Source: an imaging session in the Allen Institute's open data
# The cells that fire when a running mouse faces a blank screen

In the upper layers of this mouse's primary visual cortex, about one imaged cell in twenty was much busier on a blank screen than during drifting stripes. As a group these cells became several times more active when the mouse ran, and the stripes nearly shut them off. The other cells did the reverse. Their average activity ignored running while the screen was grey, but running amplified their responses once stripes appeared.

Running therefore reached two populations in two ways, and the stimulus decided which one showed it. More generally, a wide pattern raised the total estimated firing of these cells by only about a quarter. It excited a few cells strongly and quietened others, and a small patch of the same pattern drove the local population harder.

## The circuit and the experiment

Excitatory cells in layer 2/3 of primary visual cortex combine input from layer 4 and the thalamus with signals from neighbouring cortex, and pass the result to higher visual areas. Local inhibitory cells restrain them. Somatostatin cells respond well to large, high-contrast patterns and inhibit the excitatory cells. VIP cells become active during running and inhibit the somatostatin cells. Neither inhibitory type was targeted here, so every mechanism offered below is an inference.

The animal was a four-month-old female whose upper-layer excitatory cells, marked by the gene Cux2, carried the calcium indicator GCaMP6f. A two-photon microscope followed 784 cells about 9.5 times a second. They lay at four sites, each imaged at about 140 and 240 micrometres deep. The mouse was head-fixed on a freely turning disc and had no task.

For ten minutes, small striped patches appeared back to back at 81 positions, for a quarter of a second each. Then came 56 minutes of wide drifting gratings, each lasting 1 second and followed by 1.25 seconds of grey. The exact sizes of the two stimuli were not recorded. There were 100 gratings, each shown 15 times: four directions, five stripe widths (0.02 to 0.32 cycles per degree, coarse to fine) and five drift rates (1 to 15 Hz). The mouse divided this time into five running bouts and four rests, giving 631 clear running trials and 735 still ones. That alternation separates the effects of running from those of elapsed time.

Activity is given as the percentage rise in a cell's fluorescence above its baseline. "Inferred spiking" is an estimate of firing made from the same signal, not a count of spikes. Shaded bands and error bars in the figures are standard errors across trials.

## A small group carries the running signal on a blank screen

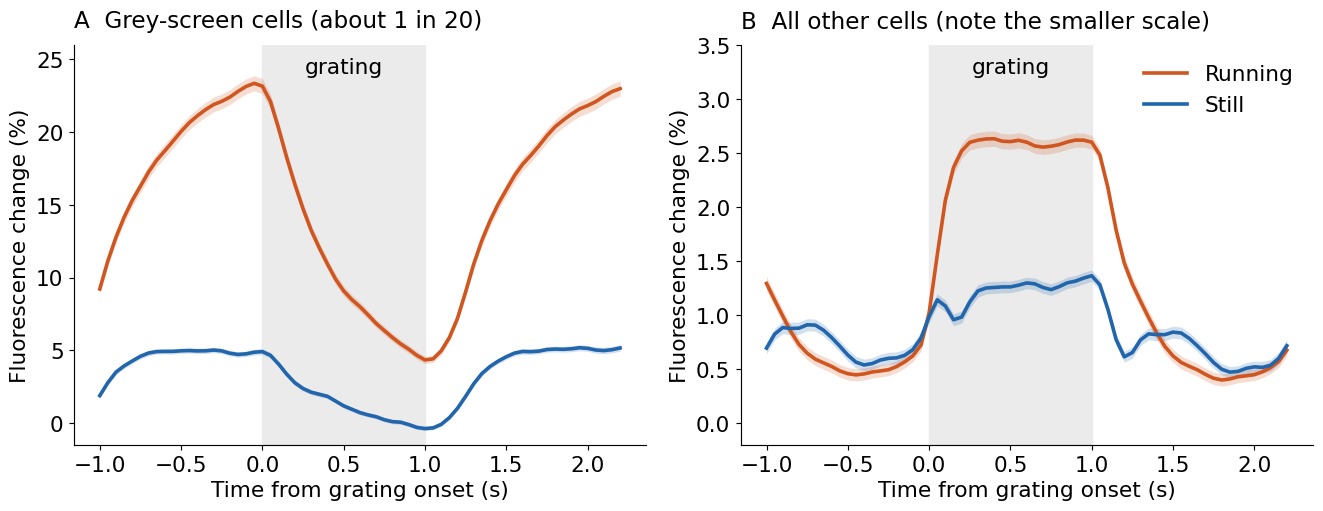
Forty-five cells, 6% of the population, were clearly less active during gratings than in the grey gaps. Stricter or looser thresholds give roughly half or twice as many. They occurred at all four sites and both depths. I will call them grey-screen cells.

Measured on trials other than those used to identify them, they averaged 22% above baseline late in the gap when the mouse ran, and 5% when it sat still. All the other cells averaged 0.5% and 0.6%, because some rose with running and others fell. The small group supplied over 40% of the population's inferred spiking in the gaps during running, and at least 80% of the net increase that running brought. In the running mouse, their inferred spiking fell to about a tenth during a grating and recovered within about 0.3 seconds of its end.

Gratings often made the mouse slow down, so these cells might simply have been reporting speed. They were not. Their fluorescence fell from 21% to 5% when the mouse braked, and from 19% to 5% when it held or increased its pace. Nor was their activity just a rebound from each grating. In the minute of uninterrupted grey that closed the session, they averaged 24% while the mouse ran. The other cells crept up to 2% in that minute, so the group's share of inferred spiking fell to about a third.

The group was not uniform. Just five cells supplied about 60% of the population's net increase with running, and the median grey-screen cell went only from 3% at rest to 12% during running. Eight of the 45 did not increase with running, and one was about seven times more active at rest. About one in five was excited by a particular grating, though suppressed on average. Two very active members were unusually large and bright and may not be ordinary excitatory cells, but leaving them out changed little.

Such cells are known from other work as suppressed-by-contrast cells. High-contrast gratings suppress many VIP cells but few excitatory cells, and running boosts the responses of both VIP and layer 2/3 cells to low contrast (Millman and colleagues, eLife, 2020). This session shows how much of the measured activity those few cells can carry. My guess is that running releases them from inhibition on a blank screen, and that a wide grating restores it through somatostatin cells. They could also be signalling that the legs are moving while the scene is not. Running in darkness, or with visual motion tied to the disc, would help tell these apart.

## A small patch outdoes a wide grating

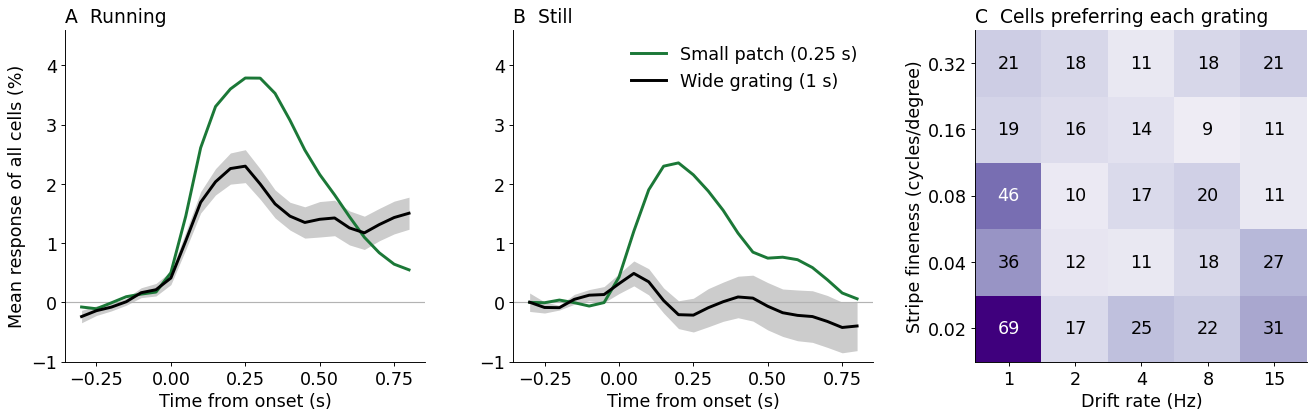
Each site looked at its own part of the screen. Among 143 cells with cleanly mapped receptive fields, the median width at half height was 15 degrees. One of the wide gratings matched the patches in contrast, stripe width (0.08 cycles per degree) and drift rate (4 Hz), which allows a comparison in the same three directions.

In the first third of a second, a patch on the local receptive field raised the average cell by 3.3%. The wide grating, which covered that same spot, raised it by 1.0%. The patch won in 74% of cells and in at least seven of the eight imaged planes. Inferred spiking showed a smaller, twofold advantage for the patch. The grey-screen cells explain only a little of this: without them, the figures were 3.3% and 1.4%.

These overall figures flatter the patch, because the mouse ran on 68% of patch trials but only 44% of the matched wide ones, and about twice as fast. The advantage nevertheless held within each state (panels A and B). During running the patch gave 3.7% and the wide grating 2.1%, and the patch still gave 3.1% when the fastest running was left out. In the still mouse the patch gave 2.1% and the wide grating gave no net response, −0.1%.

This is probably surround suppression, in which stimulation outside a cell's receptive field recruits inhibition. Running is known to weaken it (Ayaz and colleagues, Current Biology, 2013). Here, though, running added a similar amount to both responses, so weaker suppression cannot be separated from a general rise in drive. The comparison also rests on just 45 wide-grating trials, shown later in the session and with gaps that the patches lacked.

## A few cells at a time name the grating

The weak average hides a precise code. In all, 530 cells (68%) distinguished among the gratings, in both fluorescence and inferred spiking. A typical grating lifted only 13 cells, under 2% of the population, by more than 20%. Among the 193 strongly tuned cells, the median cell gave at least half its peak response to just 3 of the 100 gratings. One second of population activity identified the exact grating on 57% of held-out trials, where chance is 1%. The population's average activity alone managed 2%.

Preferences gathered at the edges of the tested range (panel C above). The coarsest, slowest stripes were the favourite of 69 cells, about three times an even share. Fast motion had its own specialists. Of the 78 most reliable cells, 42 preferred 8 or 15 Hz, and 70 preferred the three coarsest stripe widths. The two depths showed no difference in reliability that held across all four sites.

Such sparseness is expected if broad inhibition lets only the best-matched cells cross threshold. Some of the crowding at the edges must also come from cells whose true optimum lay outside the range.

## Running switches the average response between two levels

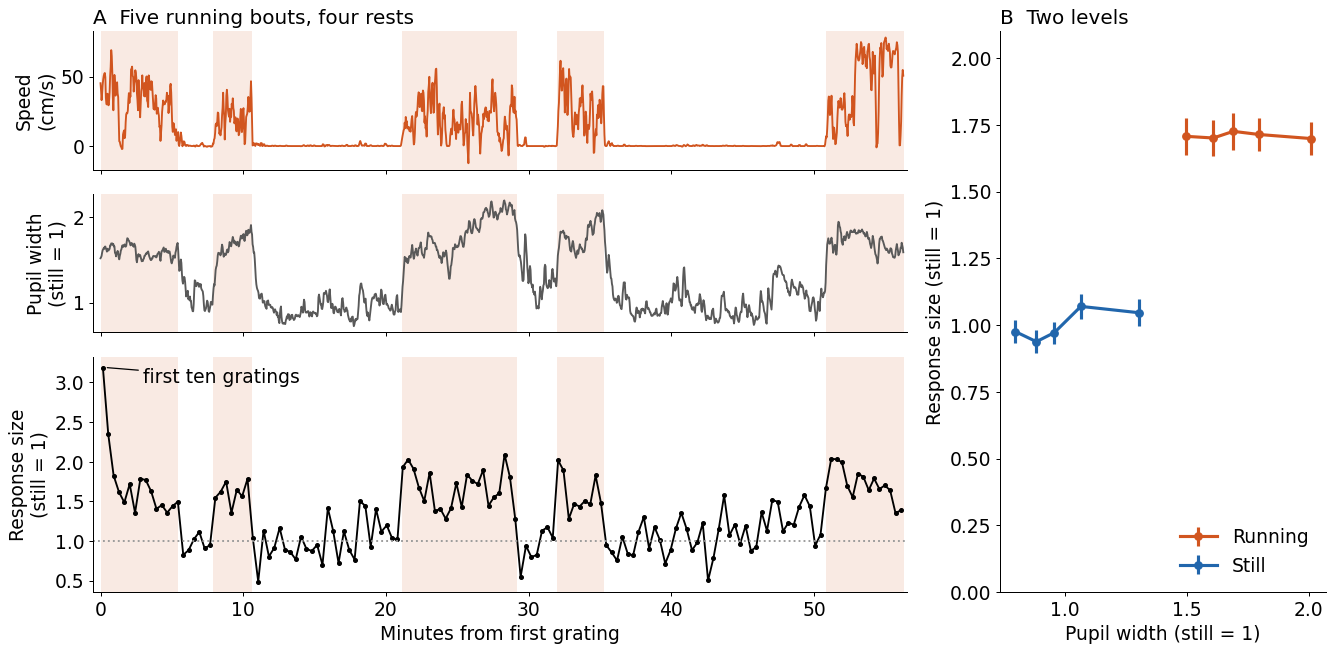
The strongly tuned cells responded 1.7 times as much during running as at rest. The step recurred at every change of state. With the resting average set to 1, the five running bouts gave 1.58 to 1.78 and the four rests gave 0.86 to 1.06. Across all tuned cells, 74% responded more to their best grating during running. The code improved too: with equally few trials to learn from, the exact grating could be read on 48% of running trials and 34% of still ones.

The two levels describe the group. Individual cells ranged from a loss of response to a more than threefold gain, and brief shuffles between bouts gave an intermediate 1.3.

That running amplifies responses is well known. What stands out here is how little the amplification followed the pupil, the usual gauge of arousal. During running, pupil width ranged from 1.5 to 2.0 times its resting mean while responses stayed between 1.70 and 1.73. At rest, it ranged from 0.8 to 1.3 while responses stayed between 0.94 and 1.07. Speed mattered modestly, with 1.60 below 15 cm/s and 1.84 above 50 cm/s.

The transitions separate the two influences best. In the nine seconds after a bout ended, responses had already dropped to 0.83, although the pupil was still 1.6 times its resting width. In the nine seconds after a bout began, they were at 2.12 with a smaller pupil, 1.4 times resting width. In the nine seconds before a bout they stood at 1.08, giving little warning of it. These figures rest on four starts and four stops.

The cells evidently follow a signal tied closely to locomotion, and extra light entering a wide pupil cannot be the main cause. Acetylcholine acting through VIP cells is a candidate, although that simple account is known to be incomplete when a stimulus is present (Dipoppa and colleagues, Neuron, 2018). An arousal signal that moves faster than the pupil would fit equally well.

## The first responses halved in about a minute

The first wide gratings drew the largest responses of the hour. On the same scale, the first ten gave 3.2, the next ten 2.35 and the third ten 1.8. The rest of that running bout averaged 1.6. The cells thus lost about half their response in about a minute. No later stretch of ten running trials matched the first.

The pupil was no wider than usual for running, and tissue brightness barely changed. The mouse had started to run about 20 seconds earlier, and fresh bouts brought an overshoot of their own. That can explain only part of the excess, since the first ten gratings of later bouts averaged 2.2.

After that minute the cells did not tire. The last running bout, more than 50 minutes on, gave 1.78. Nor did one strong response weaken the next. When a cell was driven on two successive trials, its second response was 1.05 times the expected size, within the chance range of 0.89 to 1.10. No fatigue from a one-second grating was detectable after the gap.

The early decline may reflect slow adaptation to repeated wide-field contrast, or the fading of a novelty signal. It happened once, so this session cannot choose between them.

## Slow and fast gratings leave opposite traces

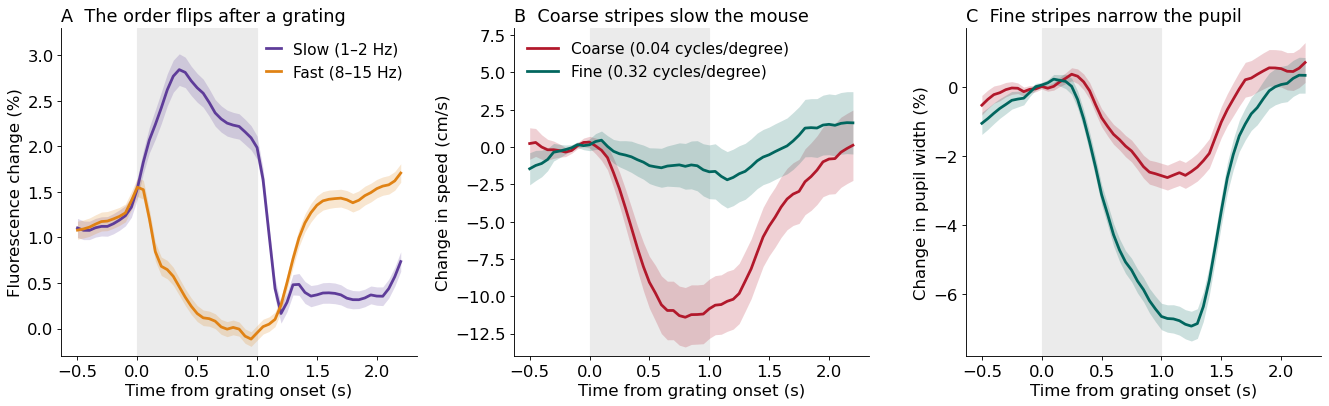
Fluorescence after a coarse grating depended on how fast the stripes had moved. Panel A follows the roughly 570 cells that fast gratings drove no better than slow ones, measured on separate trials. Late in a slow grating (1–2 Hz) they averaged 2.2%, and late in a fast one (8–15 Hz) they averaged zero. Once the screen turned grey, the order flipped. Between 0.6 and 1.2 seconds later they averaged 0.4% after slow gratings and 1.5% after fast ones.

Lingering calcium cannot produce a reversal. Across the whole population the difference appeared in every plane, both running and at rest, and survived allowance for speed and pupil size. It lasted about two seconds, into the next grating, yet did not measurably alter that grating's response in the strongly tuned cells.

The shift was shared across the tissue and did not depend much on what each cell had just done. It was about one percentage point even in the least tuned quarter of the cells, and just as large in the mesh of fibres around them. Strongly tuned cells showed no dip in inferred spiking after their own best grating.

My guess is that the whole local network dips after slow gratings and rebounds after fast ones. Delayed activity lasting about two seconds has been recorded electrically in mouse visual cortex after briefly flashed gratings (Funayama and colleagues, PLoS Biology, 2015). But changes in blood volume can also dim fluorescence everywhere on this timescale. Inferred spiking was about a fifth higher after fast gratings than after slow ones, though the largest calcium events differed less, so the effect may be only partly neural.

About twenty cells, several of them also grey-screen cells, gave a distinct burst when a grating ended, typically peaking half a second later. In at least half, its size depended on which grating had just gone.

## Legs and pupil respond to different stripes

Although nothing was asked of it, the mouse reacted to the gratings (panels B and C above). During running bouts, stripes of 0.04 cycles per degree cut its speed by 11 cm/s, or 35%. The finest stripes cut it by only 4%, and the other widths by 16–19%. The two coarsest widths worked best when they drifted fast, taking off 13 cm/s against 4 cm/s when slow. The braking was evident by 0.3 seconds, and coarse stripes slowed the mouse in all five bouts.

The pupil had a different preference. It narrowed by almost 7% for the two finest gratings and by 1% for the coarsest. It also narrowed by 5–6% for drift rates up to 4 Hz, but by only 1% at 15 Hz. It behaved much the same whether or not the mouse was running. A fixed difference in brightness between gratings and grey would not be so selective, though the brightness of each grating was not recorded.

The imaged cells showed no sign of commanding either reaction. Across the 25 combinations of stripe width and drift rate, their mean fluorescence response was unrelated to braking or to constriction. Inferred spiking was actually lower for the gratings that narrowed the pupil most. With the grating and prior behaviour accounted for, activity in the first quarter second did not predict how hard the mouse would brake (correlation near zero), although calcium imaging could miss so brief a signal. Activity half a second to a second in did track the slowing (0.39), by which time it was under way.

The cells may register the braking after it starts, but the surrounding fibres tracked it at least as well, so movement of the tissue could contribute. My guess is that both reactions run through midbrain pathways with their own stimulus preferences, though deeper cortical cells, which were not imaged, could play a part.

## What this session adds

Surround suppression, sparse tuning and amplification by running are established properties of mouse visual cortex. This one session, in one mouse, shows how unevenly they are shared out. In the grey gaps, the net rise with running sat mostly in a few dozen cells, and above all in five of them. When a grating appeared, those cells fell quiet and a dozen or so specialists responded strongly, on average 1.7 times more so if the mouse was running. An area listening to this circuit would learn far more about the grating from which cells were active than from how much activity there was.

